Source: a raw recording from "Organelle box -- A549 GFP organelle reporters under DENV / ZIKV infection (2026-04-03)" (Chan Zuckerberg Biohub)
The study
Live human lung adenocarcinoma A549 cells, each well carrying one GFP-tagged organelle marker, are imaged in 3D every 6 h on a spinning-disk confocal, with dengue virus, with Zika virus or uninfected (two replicate wells). For this marker there are 9 dengue fields, 9 Zika fields and 16 control fields; fields of one well may overlap and are not independent replicates.

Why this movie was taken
It is one of many fields in a systematic collection, not chosen for what it shows. Left panel: GFP-tagged NCLN, marking the endoplasmic reticulum, as a maximum projection that may not span the full cell depth; gamma 0.7, fixed contrast, and the brightest parts can saturate. Right panel: label-free phase of the same field, one plane, reconstructed from brightfield. Scale 0.352 µm per pixel. There are only 4 frames, at 0, 6, 12 and 18 h after the first; filming began a few hours after virus was added, dose not given. No channel reports which cells are infected. Cells can move, divide or detach unseen between frames. Bleaching, drift and focus are not corrected.

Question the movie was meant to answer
Do the distribution and brightness of the ER marker, and the shape and number of the cells, change over 18 h in a dengue-exposed well, and how does this compare with Zika and uninfected wells?

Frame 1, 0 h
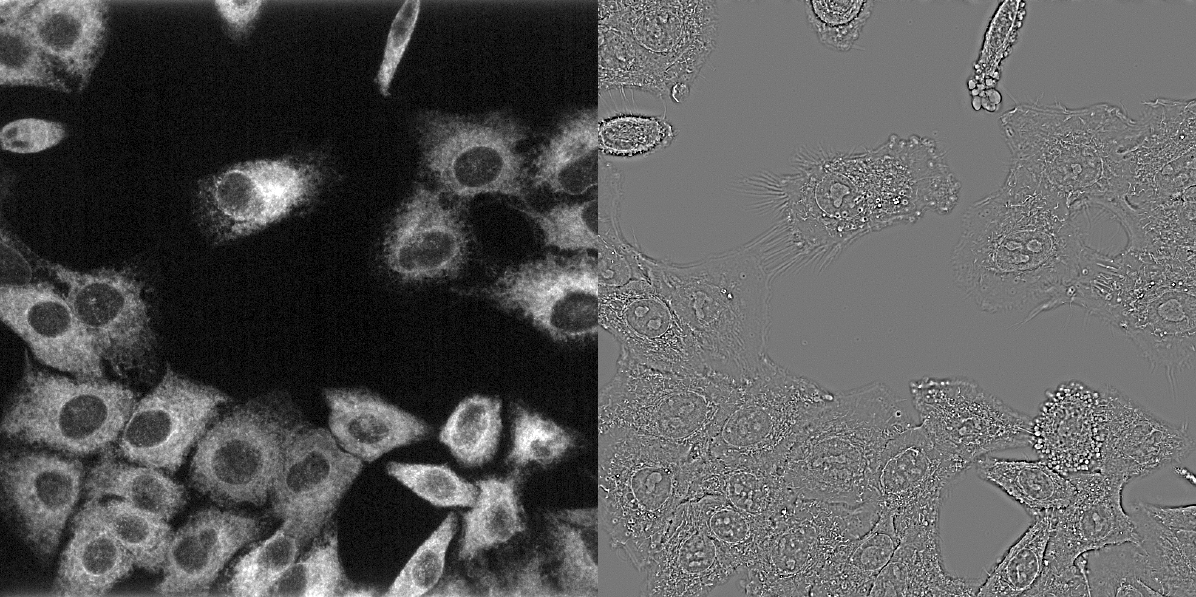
A549 lung epithelial cells here carry GFP on nicalin (NCLN), an ER membrane protein. In other work, NCLN partners with TMEM147 and NOMO at the translocon, where ribosomes insert multi-spanning proteins into the membrane. The marker therefore follows the continuous ER, from nuclear envelope to peripheral network. Dengue depends on this organelle: its polyprotein is made and inserted there, and its replication proteins bend ER membrane into vesicles, typically over many hours. The movie asks whether that remodelling, or the cell's stress response, alters ER layout, NCLN level or cell survival.

A few hours after exposure, most cells still have an ordinary ER: NCLN fills the cytoplasm as a fine mesh, outlines many nuclei as a thin rim and thins toward the flat edges. The cells form spread islands with open substrate between them. One isolated cell trails retraction fibres opposite a ruffled edge, so it is probably migrating, and its ER is concentrated on the ruffled side of the nucleus. Compact cells look brighter, perhaps only because they are thicker. A few already look stressed: one is packed with granules or surface blebs, and a narrow cell bears blebs at one end. Neither sign identifies infection, since uninfected cultures also contain dying cells.

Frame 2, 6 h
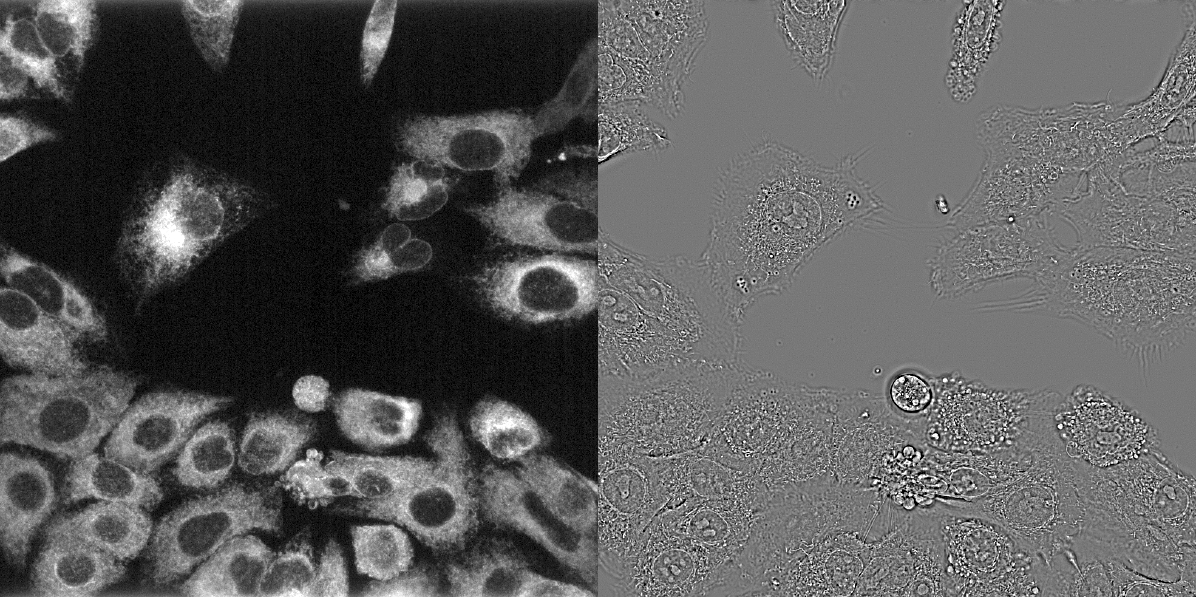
The ER has become lopsided in two neighbours at the edge of the right-hand group while most cells keep an even mesh. NCLN has gathered into a dense patch beside each nucleus, leaving the rest outlined mainly by its envelope; both nuclei are lobed or double. These two are probably fresh daughters: one cell with an even ER and an oval nucleus held this place at 0 h, its neighbour is still there with a nucleus of unchanged size, and the pair together carry about as much NCLN as that one cell did. Their odd nuclei would then suggest a faulty mitosis. Phase shows both already widely spread. Dengue also draws ER into perinuclear replication sites, but in other work such masses rise from about 16 h after Zika infection (PMC10754076), so recent division is the simpler reading; an arriving neighbour is not excluded.

The isolated cell shows polarity instead: its ER mass has switched sides of the nucleus, and it now has a broad edge there and a tapered tail opposite, so it has probably reversed direction.

In the lower island, cells have filled a gap, while one blebs heavily, with NCLN inside the blebs, and a small sphere beside it is probably a dying cell or a fragment. Several others there have a granular or finely blebbed surface. The narrow cell, if the same one, has lost its large terminal blebs but keeps small ones, so blebbing need not mean imminent death.

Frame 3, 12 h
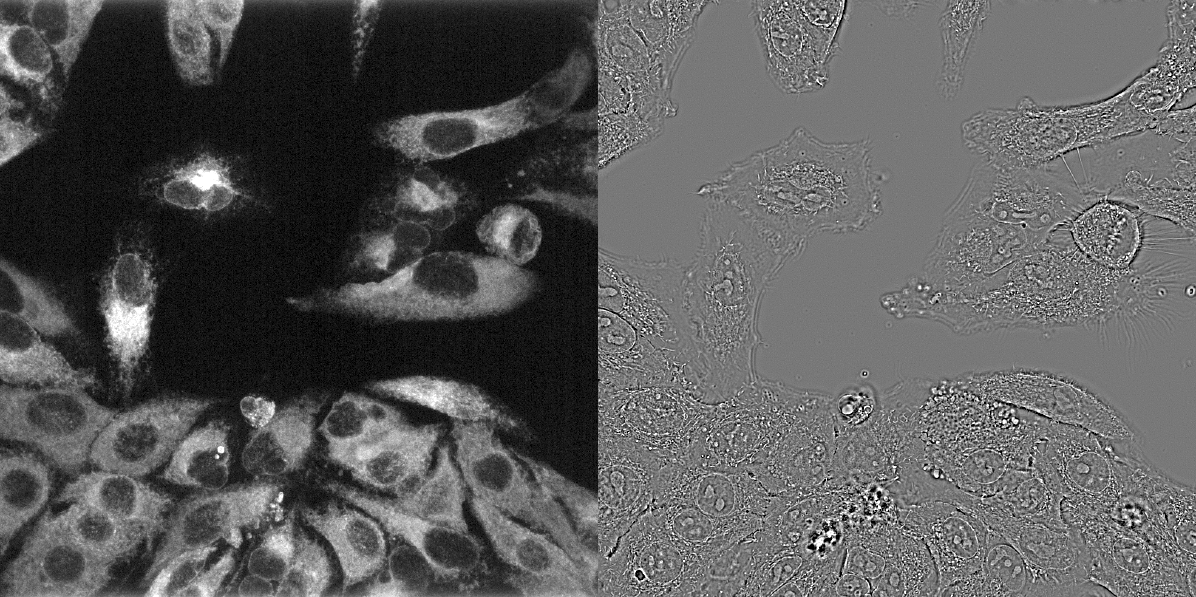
The population is still dividing, with no shared ER collapse. The isolated cell has probably divided: two smaller, touching cells now occupy its area, both carrying its unusually bright NCLN. The ER lies mainly on the far side of each nucleus from the other cell, a mirror arrangement that fits daughters polarised to move apart. One has a lobed or double nucleus, as both cells of the lopsided pair did. An unseen arrival remains possible. In the right-hand group, a rounded cell held by retraction fibres, with a band across its middle in phase, is probably in metaphase.

The two lopsided neighbours keep their patches with no obvious progression. Since the isolated cell's probable daughters look similar, this layout fits the aftermath of division and is a weak sign of infection, though it does not exclude it.

In the lower island, the heavily blebbing cell has probably died, leaving NCLN-bright fragments and refractile clusters. The nearby sphere has shrunk and become vacuolated, supporting a dying cell or remnant. Most surrounding cells remain spread with an even ER, although one granular cell now holds several ER-free compartments, either vacuoles or nuclear lobes. Death is still confined to a few cells, and its cause is unknown. The narrow cell at the top edge, if the same one, has flattened and lost its remaining blebs, so it has probably recovered.

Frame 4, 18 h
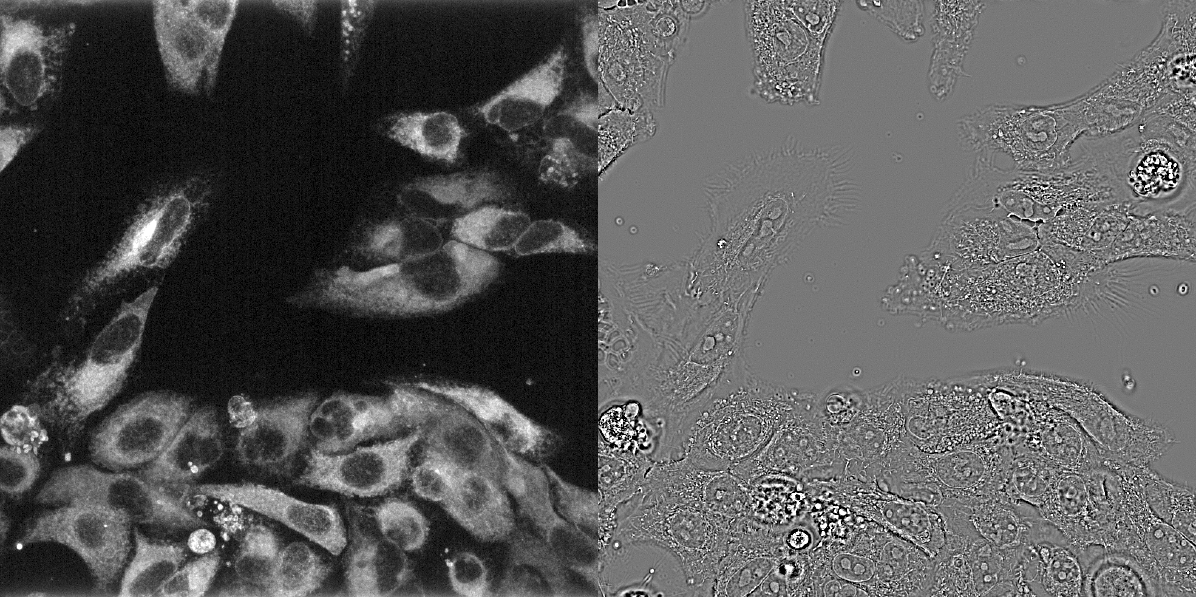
The population keeps dividing while more cells die, and the ER still shows no shared rearrangement. In the right-hand group, two adjacent, NCLN-bright cells now occupy the rounded cell's site, so it probably completed division and its daughters respread. The elongated cell at the top of that group has probably divided too: two compact cells with clearly smaller nuclei lie along its former length, as bright as it was. Beside them, a refractile, granular sphere with clumped NCLN is probably dying, and another dark, refractile clump sits at the edge above it. A third dying sphere has appeared at the left edge, where a spread cell lay at 12 h; two spread cells next to it have gone, leaving faint, NCLN-poor remnants, so they probably died or left. Debris has spread in the lower island. Viral injury is possible, but nothing here marks infected cells.

The isolated cell's probable daughters did not separate as their mirrored ER suggested. Both shifted the same way by roughly 15 µm, and the upper one left a fan of fine retraction fibres behind while its ER swung to the new front. The lower one's NCLN has dimmed by about a quarter, partly because it spread and the whole field faded, with coarse ER clumps near its front.

Of the two lopsided neighbours, the upper has loosened its patch into a broad, still one-sided ER, and the lower keeps a weaker patch. This favours relaxation after division over progressive viral remodelling, without proving it.

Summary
A549 cells maintain a continuous ER, marked by nicalin, a translocon-associated membrane protein (PMC7505659). In other work, dengue makes its polyprotein on this organelle and reshapes its membrane for replication. At 0 h most cells had a fine cytoplasmic mesh and many nuclei a thin envelope rim; a few already looked stressed. By 6 h one cell of the right-hand group had probably divided into two spread neighbours with ER gathered beside lobed nuclei, and a lower-island cell blebbed heavily. By 12 h that blebbing cell had probably died, leaving NCLN-bright fragments, while the isolated migrating cell had probably divided and another cell was probably in metaphase. By 18 h that mitotic cell had probably produced two respread daughters, an elongated neighbour had probably divided, the lopsided ER had loosened, and at least three more cells looked to be dying. Surviving cells continued to move, fill gaps and divide. The ER changed with each cell's movement, division or death, without a shared transition that would suggest synchronous viral remodelling.

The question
The movie answers this partly. ER layout changed in individual cells, most clearly the lopsided pair (6 to 18 h) and the isolated cell (0 to 6 h), but most cells kept an even mesh in all four frames. NCLN showed no shared rise or collapse: its median fell about 15% by 18 h, as it did in two uninfected fields (12 and 22%) and two Zika fields (14 and 18%), so the fading is not specific to dengue. Cells changed shape as they migrated and rounded. Division and death both occurred, but movement across the field edges, helped by a drift of several micrometres, prevents a reliable net count.

The clearest difference from the uninfected fields is death and filling-in. By 18 h this field and a second dengue field each held about five or more refractile dying cells or debris clumps; the two uninfected fields showed no comparable cluster, and the two Zika fields only a few. Cell-covered area stayed near half of this field (50 to 53%), while it grew by about 40% in both uninfected fields and by 16 to 34% in the other dengue field and the Zika fields. The Zika fields also held several cells with a compact, persistent ER mass beside the nucleus, which resembles the perinuclear replication sites reported for Zika and dengue (PMC10754076); in this field the nearest match, the lopsided pair, loosened instead. These are six fields from four wells, the two dengue fields share one well, and no marker reports infection, so the differences suggest a dengue effect on survival without proving it.

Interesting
1. The ER mass follows cell polarity. It changed sides in the isolated cell between 0 and 6 h, and in its upper probable daughter it swung to the new front by 18 h. A frontally biased ER is reported in other migrating cells (PMC7195445). It may supply secretion toward the front, or simply follow cell shape. Moderately sure of the association, not its cause. Test: image every few minutes with Golgi and microtubule markers, then disrupt microtubules.

2. The narrow cell at the top edge, if the same one, lost its large blebs by 6 h and the rest by 12 h, when it had flattened, and showed beaded NCLN at 12 and 18 h while still attached. This could be a thin, sparse network, ER fragmentation or ER-phagy. Low confidence, because the field edge cuts it off. Test: a luminal ER marker with FRAP, LC3, and viral dsRNA or NS3 staining.

3. Lobed or paired nuclei appeared in cells that had probably just divided: both cells of the lopsided pair at 6 h and the upper probable daughter at 12 h. Faulty chromosome segregation, or the aneuploidy common in A549, could explain this; lobed nuclei also occur in the uninfected fields. Moderately sure of the shapes, less of the divisions. Test: DNA and lamin labels with frequent imaging in all conditions.

